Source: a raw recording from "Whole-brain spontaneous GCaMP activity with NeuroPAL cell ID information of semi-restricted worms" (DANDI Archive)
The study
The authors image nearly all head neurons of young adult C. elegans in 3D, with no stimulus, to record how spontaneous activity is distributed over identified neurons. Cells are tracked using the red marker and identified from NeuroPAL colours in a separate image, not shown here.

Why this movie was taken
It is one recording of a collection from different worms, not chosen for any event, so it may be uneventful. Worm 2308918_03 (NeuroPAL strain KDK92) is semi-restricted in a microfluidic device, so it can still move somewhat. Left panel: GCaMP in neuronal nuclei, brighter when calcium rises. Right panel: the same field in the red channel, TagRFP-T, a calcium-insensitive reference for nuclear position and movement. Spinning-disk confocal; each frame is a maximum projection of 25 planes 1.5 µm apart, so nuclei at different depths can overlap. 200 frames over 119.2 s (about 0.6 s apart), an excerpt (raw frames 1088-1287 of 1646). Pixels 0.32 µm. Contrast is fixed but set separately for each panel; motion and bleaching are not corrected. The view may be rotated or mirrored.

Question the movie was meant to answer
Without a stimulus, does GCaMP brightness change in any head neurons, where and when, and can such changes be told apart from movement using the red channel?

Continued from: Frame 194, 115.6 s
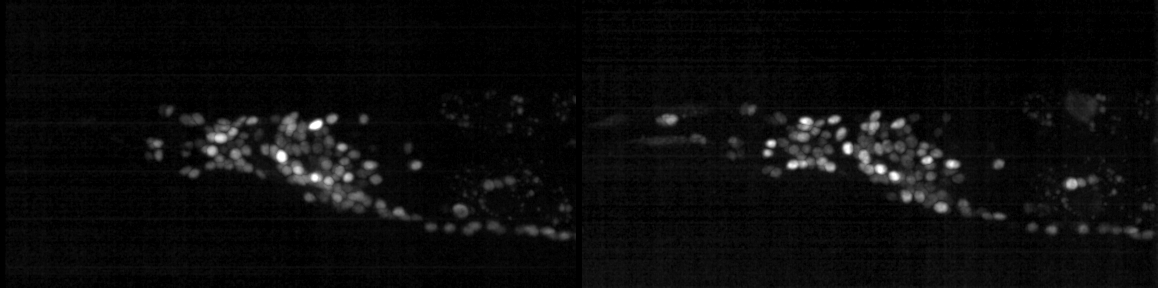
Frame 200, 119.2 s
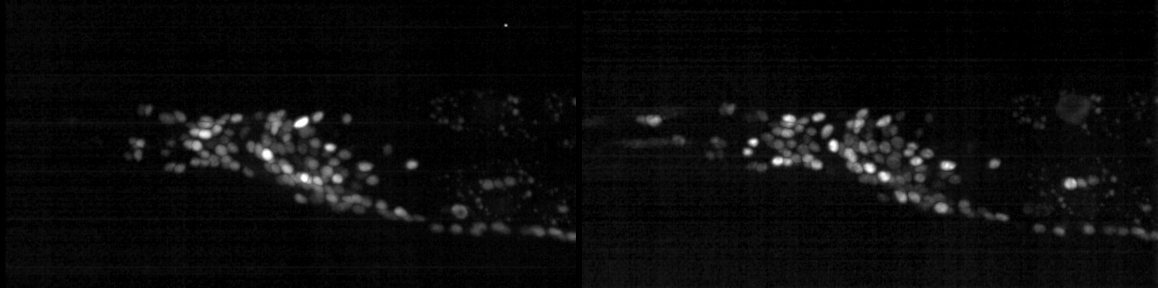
One small nucleus in the dorsal rear of the posterior cluster completes a strong calcium rise as the recording ends. Its GCaMP, already climbing at 115.6 s, gains about another 40% by 118.0 s and stays near that level at 119.2 s, while TagRFP-T holds steady. That makes depolarisation probable, although its full course lies beyond the excerpt.

The neurons behind the probable nerve ring otherwise still hold most of the calcium state that settled near 70 s. The dorsal nucleus, the nucleus at the gap's rear edge and the more posterior ventral member all keep strong GCaMP, so their probable depolarisation has now lasted almost 50 s. The nucleus between the last two looks slightly dimmer, which is not a secure event during fast movement.

The head finishes retracting by 116.8 s, about 4 µm more at the foremost nuclei, then extends by roughly 12 µm, fastest from 118.0 to 118.6 s. The cord stays within about 2 µm of its starting position, so the head again lengthens, probably as muscle relaxes.

Across the movie, then, individual neurons show transients and held states without a stimulus or TagRFP-T matches. The held states outlast the head's reversals, whereas one rear anterior neuron repeatedly brightened a few seconds after retractions. Identities and behavioural role remain unknown.

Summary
The head neurons of this worm shift calcium individually and in small groups without a stimulus. Depolarisation opens calcium channels, and GCaMP reports the resulting nuclear calcium with some lag. One anterior ganglion neuron fires a transient, rising from about 10 s, brightest in the head at 13–16 s and overtaken by about 20 s. From 20.4 s, a ventral group behind the probable nerve ring holds high calcium; a neuron just dorsal to it peaks near 17 s, fades, and rivals the group by 49.7 s. From 60–62 s to about 70 s this pattern gives way: a nucleus at the rear edge of the ring gap, two ventral and posterior to it, a dorsal nucleus and a small dorsal rear nucleus rise together. The last fades by 89 s and rises again from 111 s; the others dip near 93 s but most stay high to 119.2 s. A neuron at the dorsal rear edge of the anterior ganglion has transients near 54 and 109 s, the second with a ventral ganglion neuron. Another anterior neuron rises repeatedly, usually 2–4 s after the head retracts. The head lengthens and shortens throughout, probably through body-wall muscle. One whole-body backward slide at 50.9 s reverses within seconds.

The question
Yes: GCaMP changes in neurons of the anterior ganglion and of the ganglia behind the probable nerve ring. Of 56 nuclei that could be followed with steady TagRFP-T, 24 vary more than twofold in GCaMP, although overlap may account for some. The best evidence is the anterior transient (10–20 s), the isolated transients near 54 and 109 s, and the 60–70 s switch: the dorsal, rear-edge and posterior ventral nuclei gain two- to threefold while TagRFP-T shows no equal gain. The switch persists through head reversals, so movement alone does not explain it. The red channel can exclude displacement as the cause of a signal, but not a real link to movement: the anterior neuron that follows retractions keeps a steady TagRFP-T. Weak or single-frame changes, such as the ventral jump at 50.9 s, stay ambiguous in a projection and need 3D tracking. Identities and behavioural role remain unknown.

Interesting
1. The nuclei that rise together at 60–70 s and hold for almost 50 s include three (dorsal, rear-edge, posterior ventral) that were also brighter in the first 10 s and then faded. This could be re-entry into a shared circuit state as the ventral group loses its lead. I am fairly sure of the joint rise, but its meaning is a guess. NeuroPAL identities, correlations over the full recording and silencing of candidate cells would test it.

2. One neuron near the rear of the anterior ganglion peaks at about 15, 35, 53, 67, 92 and 108 s, each 2–4 s after a retraction maximum, with little TagRFP-T change; it misses the retraction at 25 s. It could be a head motor neuron or a stretch-sensitive cell. In other worms, RME head motor neurons show calcium correlated with head bending [PMC4854516]. I am fairly sure of the timing, not of the cause. Its NeuroPAL identity, and recording with muscles paralysed, would separate drive from sensation.

3. Dorsal gut shifts about 6–7 µm during some retractions (for example by 88.7 s), while the cord moves 1–3 µm. Head shortening may be dorsally biased, or the device may restrain the ventral side. Confidence is low. Imaging muscle calcium in worms loaded in different orientations would separate these.

